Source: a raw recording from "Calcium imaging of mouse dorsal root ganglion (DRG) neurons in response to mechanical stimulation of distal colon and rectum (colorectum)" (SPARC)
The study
The authors characterise how colorectal sensory neurons respond to mechanical and chemical stimuli (acidic hypertonic solution, inflammatory soup) and map where these neurons lie in thoracolumbar and lumbosacral ganglia.

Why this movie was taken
It is one of many recordings covering different ganglia, mice and stimuli, and was not chosen for what it shows. It films the L6 ganglion of mouse 20200827 (zymosan group; sex and age not given), live ex vivo and still connected to the colorectum. VGLUT2 sensory neurons express GCaMP6f (brighter when calcium rises); widefield. Only a small share of a ganglion's neurons serve the colon. The stimulus, read from the file name, is probably graded distension (steps from 15 to 60 mmHg); onset times are not recorded. Left panel: fluorescence as deposited, reduced in size. Right panel: the same field, aligned, showing each spot's rise over baseline relative to its surroundings (black none, white 14%), lightly smoothed. It hides field-wide changes; focus shifts, movement or debris can light it up, and rings or crescents are probably dust. 175 frames, one in 7 of 1225, so brief events can be missed. No time stamps (complete recordings in the series last about 30 to 35 s); scale unknown.

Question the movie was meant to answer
Do any neurons in this ganglion change their calcium signal during the recording, and if so which, when and for how long?

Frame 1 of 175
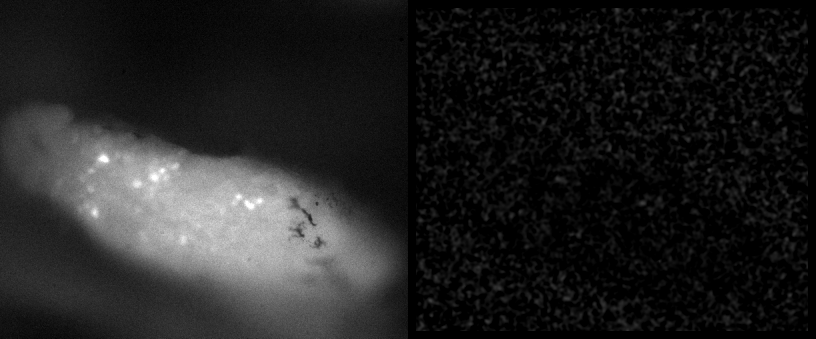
The L6 ganglion holds the cell bodies of sensory neurons, each sending one axon branch to peripheral tissue and another to the spinal cord; only a few percent supply the colorectum (3.3% of VGLUT2-lineage neurons in a tracing study of L5 to S1, PMC6513768). When the gut wall is stretched, mechanosensitive endings there depolarise and fire, and spikes reaching the soma open voltage-gated calcium channels. GCaMP6f binds the incoming calcium and brightens, so the soma reports, with some lag, what its distant ending senses. Stepped distension, if that is the stimulus, would separate low-threshold afferents from those needing noxious pressure; in other work, zymosan in the colon makes mice hypersensitive to distension (PMC3477568).

The ganglion is now at rest as far as the frame can tell: the change map holds faint speckle, on and off the tissue alike, and two very faint marks on bright somata, one in a cluster toward one end and one in a small mid-ganglion group, which barely exceed it. About a dozen somata already stand out, in those two groups and a few scattered singly. Their steady brightness may reflect strong GCaMP expression, a superficial position or high resting calcium, perhaps from damage during dissection, so it does not mark them as colon afferents. Most neurons merge into a diffuse glow, blurred by out-of-focus light. The dark branching patches are probably pigment cells in the ganglion's covering, which would hide neurons beneath.

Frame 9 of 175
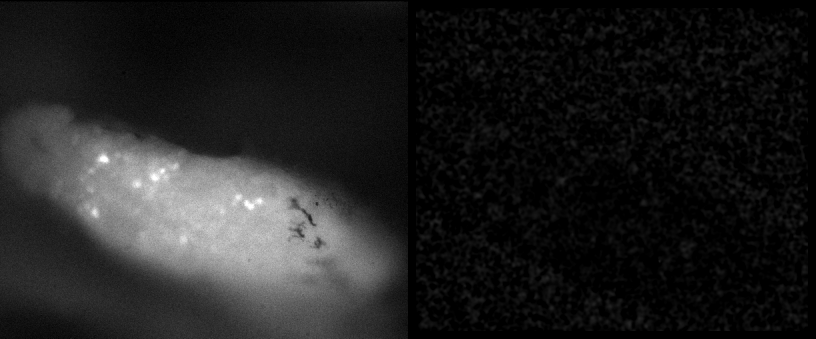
The ganglion stays at rest: no neuron shows a clear calcium rise, and the same bright somata keep their relative brightness. If this recording lasts as long as others in the series, the interval covers only about 1.5 s. Distension may not have begun, or its first step may only just be starting: in another recording of the series, labelled as graded distension, the tissue is first displaced at about frame 8. A single spike typically lifts an in-focus DRG soma by just over 3% in this kind of preparation (PMC6513768), close to the speckle here, so isolated spikes could pass unseen, as could activity in deeper cells.

The two faint marks on bright somata, one in the end cluster and one in the mid-ganglion group, have weakened. A slight decline from a higher resting calcium is possible, but small focus shifts or bleaching at such bright cells would look the same, so I would not count them as responses.

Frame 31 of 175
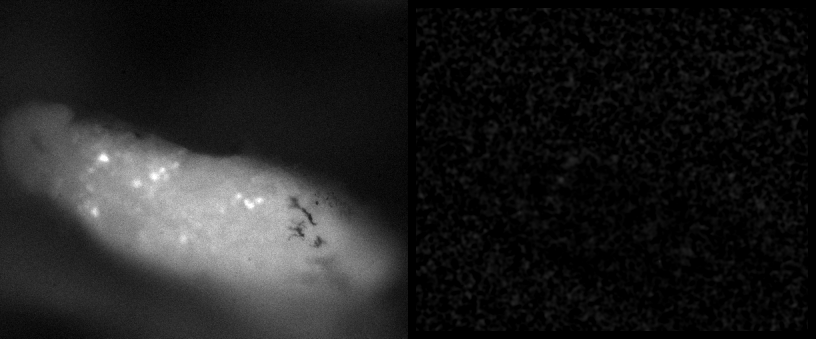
The ganglion still shows no convincing calcium response, over what would be roughly 4 s if the recording has the usual length. The bright somata keep their relative brightness, and most of the change map remains speckle.

The clearest of a few marginal flickers lies beside the end cluster, next to its bright somata on the side facing the ganglion's edge. There a faint, roughly cell-sized patch rose briefly above the speckle near frame 26 and has already weakened, reaching only about 3% over baseline. A dim or deeper neuron firing a few spikes could look like this, because out-of-focus light dilutes the GCaMP6f change. Light from the bright neighbours, shifted slightly by movement or focus, could look the same. A smaller flicker of similar height, lasting about three frames around 28, lies in the ganglion body a few cell widths from the cluster. A sustained or repeated rise at either would favour a neuron. The older faint mark on a bright soma in the end cluster also lingers without growing.

No group of afferents has been visibly recruited. If this recording follows the timing seen in a labelled distension recording of the series, where the tissue is held displaced from about frame 8 to 32, the first and weakest step is being applied now and lies below the threshold of the visible neurons. Without pressure times that remains an inference.

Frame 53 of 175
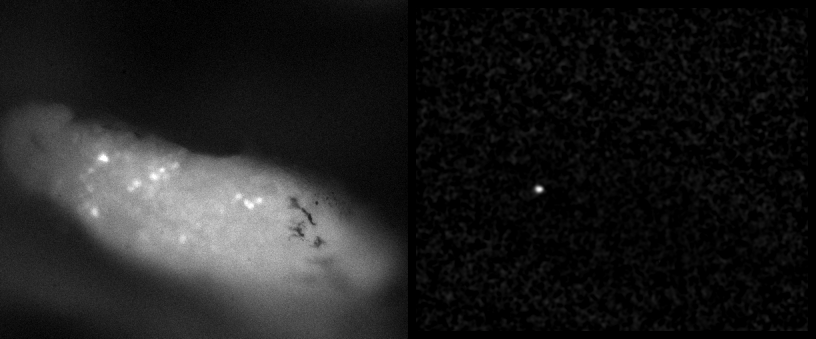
One sensory neuron has begun a clear calcium response, the first convincing event in this recording. It lies in the end cluster, touching or nearly touching an already bright soma. It was silent at frame 42, emerged around frame 46 and has brightened through frame 53, where it nears the map's 14% ceiling and shows in the raw fluorescence as a separate spot. A focus shift is unlikely, because its bright neighbours do not change with it.

At the usual recording length, this climb takes over a second. A single spike would make GCaMP6f peak and start fading sooner, so the cell is probably firing a train whose calcium entry outpaces clearance. That would suit a stretch-sensitive colon afferent recruited by rising pressure, but without a stimulus marker, spontaneous firing remains possible.

The patch followed earlier flickered and faded without growing; it is a different site, and its case as a neuron is weaker.

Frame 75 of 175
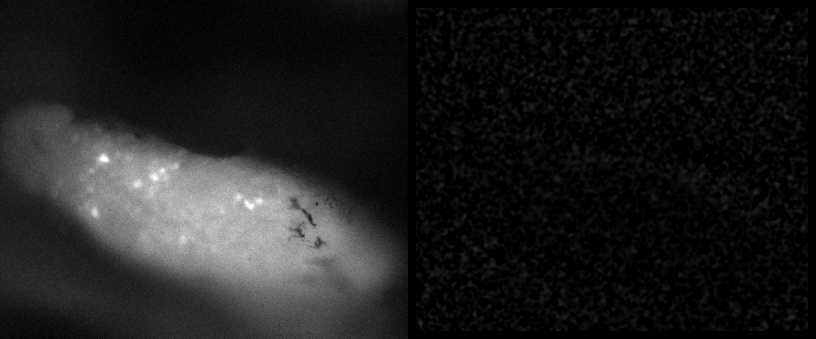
The responding sensory neuron in the end cluster has finished its calcium transient and is within a few percent of baseline. Its soma went on loading calcium after the map saturated: in the raw fluorescence it stood nearly 40% above its surroundings at about frame 61. It began to fall at 65, had halved by 69, was faint at 71, and at 75 no longer stands out beside its still-bright neighbour. At the usual recording length, the whole event lasted 5 to 6 s, with roughly 2 s of fall.

The cell has probably stopped firing or slowed greatly, letting pumps and mitochondria clear calcium while GCaMP6f releases it. The ganglion also jerks by about a tenth of this soma's width between frames 65 and 66, just as the fall begins. In a labelled distension recording of the series, the tissue is held displaced from about frame 41 to 65. If the same timing applies here, the neuron was recruited within a second of a step and fell silent on its release, as a slowly adapting stretch afferent would. No pressure trace confirms this, so a spontaneous burst is less likely but not excluded.

No other neuron was visibly recruited. The faint haze along the ganglion near frame 71 is too diffuse for a soma and probably reflects the tissue movement.

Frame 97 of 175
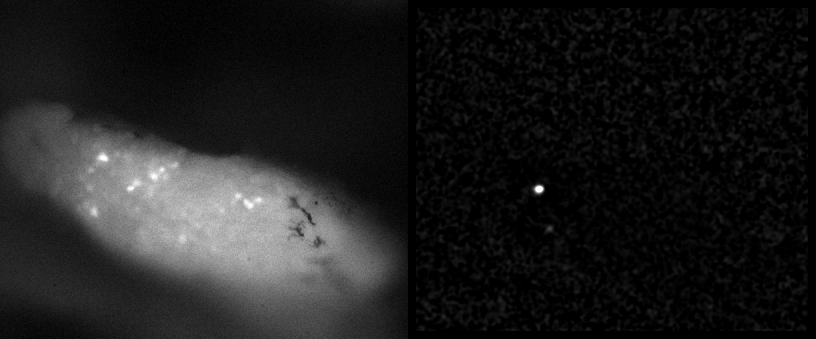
A sensory neuron in the end cluster is firing again, and its position against the same steadily bright neighbour shows it is the cell that responded before. It stayed near baseline through frame 87, rose faintly by 90, was bright by 93 and at 97 stands about 44% above its surroundings, already higher than in its first event. At the usual recording length, the two onsets lie about 7.5 to 9 s apart. The climb again suggests a spike train, with calcium entering faster than pumps clear it.

The near-complete recovery between events means the cell stayed excitable. If distension follows the timing of the series, the next step would have begun at about frame 74, so the neuron was recruited late in it, roughly 2.5 to 3 s in. A slowly yielding gut wall, a contraction or an ending still recovering could delay firing; spontaneous activity would also repeat.

Two weaker changes appear elsewhere. A compact spot in the ganglion body, at the site that flickered near frame 28, flickers again from 86 and reaches about 5% by 97; it could be another neuron being recruited. A soft patch about twice the responder's width, near the margin toward the pigmented end, flashes at 88 and is gone within about three frames. A deeper, out-of-focus neuron firing one or a few spikes would look like this, but drifting debris could too.

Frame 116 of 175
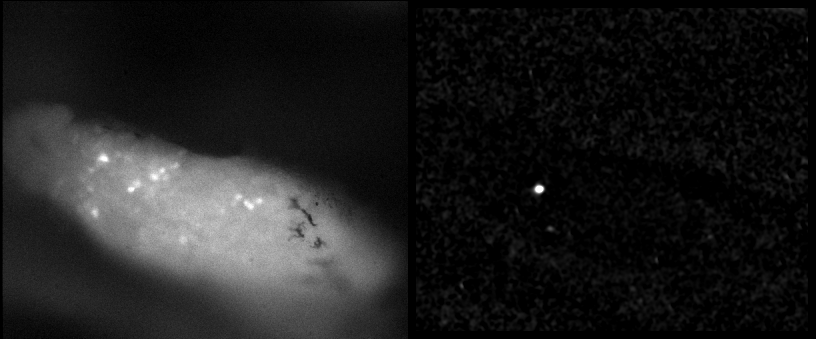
The responding sensory neuron has begun another burst before clearing calcium from the last one. Its soma peaked about 46% above its surroundings at frames 98 to 99, fell to 19% by 106, then climbed back to 48% by 111 and has held near 50% since. At the usual recording length, the fall took a little over a second and the rebound about a second. Firing probably slowed or stopped, then resumed onto residual calcium. The third onset follows the second by only 3 to 4 s, against 7.5 to 9 s before. The endings are more regular: this fall began about 34 frames after the first one did, close to the 33-frame spacing of distension steps seen in a labelled recording of the series. A cell recruited late in one step and at once by the next, stronger one would show this pattern. The ganglion shifts at about frames 105 to 107, as the new rise begins, which fits a fresh pull on the gut.

The compact spot in the ganglion body rose to 7 to 8% at 98 to 99, was nearly gone by 104, and returned from 110 to about 8% by 112 to 116, so its two rises overlap this cell's. It is a single bright point without the dark partner that a shifted structure leaves, so it is probably a second, weaker or partly buried afferent under shared drive. Tissue movement at the same time keeps this short of certain.

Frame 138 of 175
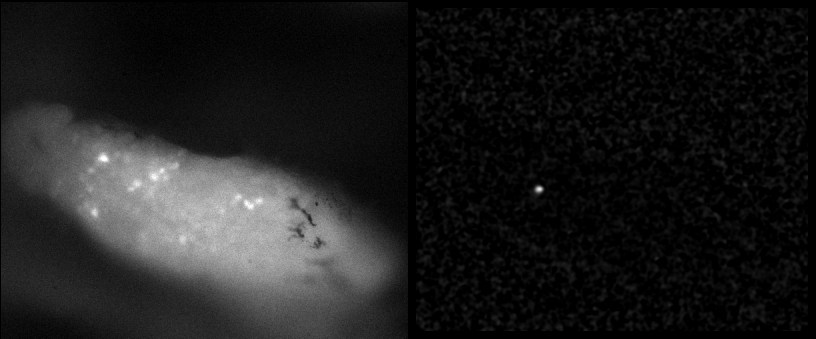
The responding sensory neuron in the end cluster has sustained its third burst and is now recovering. In the raw fluorescence its soma held about 50% above its surroundings until about frame 122 and eased only to 45% by 130, so firing stayed strong with at most slight adaptation. It then dropped from 131 to 132 onward and is at about 23% at 138. At the usual recording length that is 4 to 5 s of high calcium, against about 2 s near the peak in the first event. The cell now spikes rarely or not at all while calcium is cleared.

The second spot, in the ganglion body, fell from about 8% at 116 to 2% by 119 and was gone at 121, while this cell stayed active and the tissue stayed displaced. Movement alone would have kept it lit, so it is probably a weaker afferent that adapts faster.

The marks of tissue displacement persisted to about 131 and then largely faded, within a frame or two of the neuron's decline. In a labelled distension recording of the series, the last step's displacement also begins to subside at about 131. Release of a held distension would explain both, although no pressure trace shows it.

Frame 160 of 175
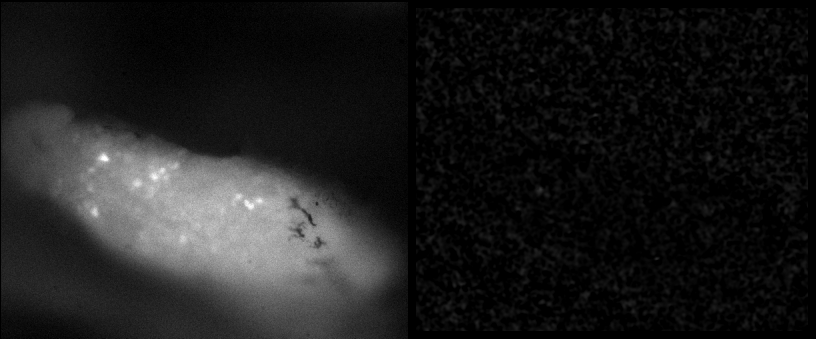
The responding sensory neuron has come down from its third burst, and its calcium is now almost back to baseline. The signal falls from about 23% at frame 138, fast at first and then slower, to 6 to 7% by 153, and then holds near that level to 160. Its soma no longer stands out beside its steadily bright neighbour in the raw fluorescence. No rebound interrupts the fall, so the cell has probably stopped firing, or nearly so.

Recovery is slower than after the first burst. That signal halved in a little under 1 s at the usual recording length; this one needed about 1.5 s, with a long tail. Single-spike GCaMP6f transients in DRG somata usually fade within 1 to 2 s (PMC6513768), so the indicator alone is unlikely to account for the tail. Longer firing probably loaded the soma with more calcium, which mitochondria can take up and release slowly; tapering spikes would look similar, and slow baseline drift could add to the last few percent.

The second spot in the ganglion body did not return. The soft patch near the margin toward the pigmented end, which flashed at frame 88, flashed again at 150 and faded by about 153. Its abrupt rise, fade within about a second and return to the same place favour a deep, out-of-focus neuron firing one or a few spikes. It came after the responder had stopped and did not accompany its bursts, so it is probably not under the same drive; debris is a weaker alternative.

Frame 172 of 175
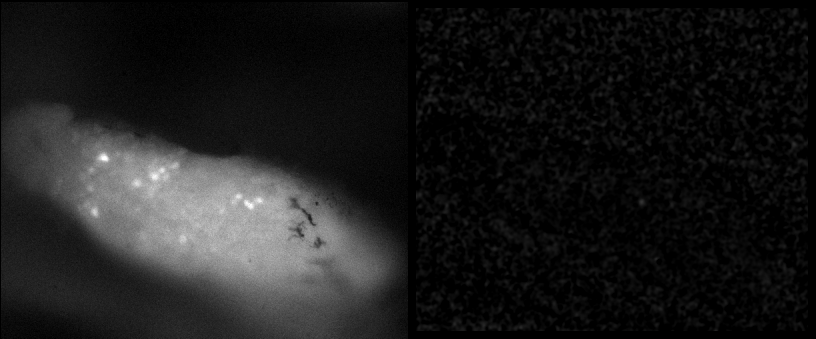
The responding sensory neuron has finished recovering. The trace left in the end cluster at frame 160 holds near 6% to about 167 and then sinks toward the noise, and no fourth burst follows. At the usual recording length, this adds about 2 s of quiet, so calcium clearance has caught up and the cell is firing rarely, if at all.

A very faint spot at the edge of the mid-ganglion bright group shows at 170 and 172. It is barely above speckle, lies where a faint mark was present at the start, and appears as the whole field dims slightly, so I would not count it as a neuron's response.

With three frames left, the answer is one clear responder with three bursts: rising at about frames 45, 89 and 107, and starting to fall at about 65, 99 and 131, the third beginning before the second had cleared. A second, weaker site in the ganglion body probably joined it at about 96 to 103 and 110 to 120. The evenly spaced endings and the tissue shifts near them fit colon afferents driven by stepped distension, but without stimulus times this is not proved. Dim, deep or pigment-covered neurons could have responded unseen.

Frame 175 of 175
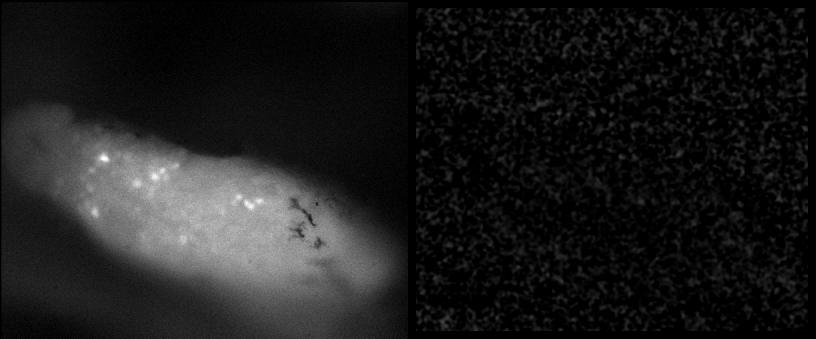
The ganglion ends the recording at rest: the responding sensory neuron stays near baseline, with no cell-sized rise in the end cluster, and no other neuron is recruited. The stronger speckle in the last frame covers tissue and empty background alike, so it is noise and not a late wave of calcium entry. The whole field also dims by a few percent over these last frames, background included, so that is not a fall in calcium either.

The very faint spot beside the mid-ganglion bright group lingers at 173 and 174 and is barely separable from speckle at 175. It never grew as the responder's bursts did, so it does not count as another responding neuron.

These frames add only about half a second at the usual recording length. They confirm that the responder recovered after its longest burst, which argues against lasting calcium overload. They cannot show whether it fell silent because a stimulus ended, because its ending adapted or because spontaneous firing paused; recorded pressure times would be needed to decide.

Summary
Stretch-sensitive endings in the colorectum fire into DRG somata, where spikes open calcium channels and GCaMP6f brightens. In this L6 ganglion one sensory neuron, beside a steadily bright soma in the end cluster, showed such calcium rises three times. Assuming a 30 to 35 s recording, it was quiet for about the first 8 s. It rose from about frame 45 (8 to 9 s), peaked nearly 40% above its surroundings at 61, began to fall at 65 and was close to baseline by 75. It rose again from about 89 (15 to 18 s), peaked near 46% at 98 and fell to 19% at 106. Before clearing that calcium it rebounded, held 45 to 50% to about 131 (22 to 26 s), and decayed to a small tail by 153. The bursts probably reflect spike trains, with pumps and mitochondria clearing calcium between them. A second site in the ganglion body rose by 7 to 8% during parts of the second and third bursts and is probably a weaker neuron. The bright somata elsewhere showed no convincing change, so their brightness is probably expression, depth or resting calcium.

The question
Yes: one neuron in the end cluster clearly changed its calcium signal, at about frames 45 to 75 (5 to 6 s), 89 to 106 (about 3 s) and 107 to 153 (8 to 9 s, including decay). Frames 53 and 97 show it active; 75 and 175 show it recovered. A second, probable neuron in the ganglion body was active at about 96 to 103 and 110 to 120. A soft, broad patch near the margin toward the pigmented end flashed for under a second at 88 and 150, possibly a deep neuron firing one or a few spikes. The movie answers clearly for the first cell and partly for the ganglion, because deep, dim or pigment-covered neurons and brief events can be missed. It does not record the stimulus, but the timing makes distension the likely cause.

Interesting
1. The bursts began unevenly but stopped at even intervals, at about frames 65, 99 and 131, and the ganglion shifted slightly near several of these transitions. In a labelled distension recording of the series (L5, another mouse), the tissue is displaced in four steps ending at about 32, 65, 98 and 131. In a second recording of this ganglion, a soma at the same place gave four bursts, the last three ending at about 66, 98 and 131. Published work with this preparation used 5-s steps of 15, 30, 45 and 60 mmHg (PMC6513768). The neuron therefore probably ignored the first step here, answered the second and fourth promptly and the third late, and stopped on each release. I am confident of the timing and fairly confident of the cause. Synchronised pressure records, repeated ramps and cutting the nerve to the colon would test it, and would show why the first step worked only in the other recording.

2. Calcium fell more slowly after the third burst than after the first: about 1.5 s to halve, against a little under 1 s, with a longer tail. Mitochondrial loading, tapering spikes or a slower release of pressure could explain it. I am confident of the difference but not of its cause. Simultaneous electrical recording and blocking mitochondrial calcium uptake would test it.

3. The second site rose late in the second burst, vanished around its dip and returned with the rebound, but disappeared by 121 while the first neuron stayed active and the tissue stayed displaced. That favours a weaker, faster-adapting afferent over a movement artefact. I have moderate confidence that it is a neuron and low confidence in its class; the second recording showed no clear rise there, perhaps because it was focused at a different depth. Full-rate traces, confocal imaging and retrograde labelling from the colon would help decide.

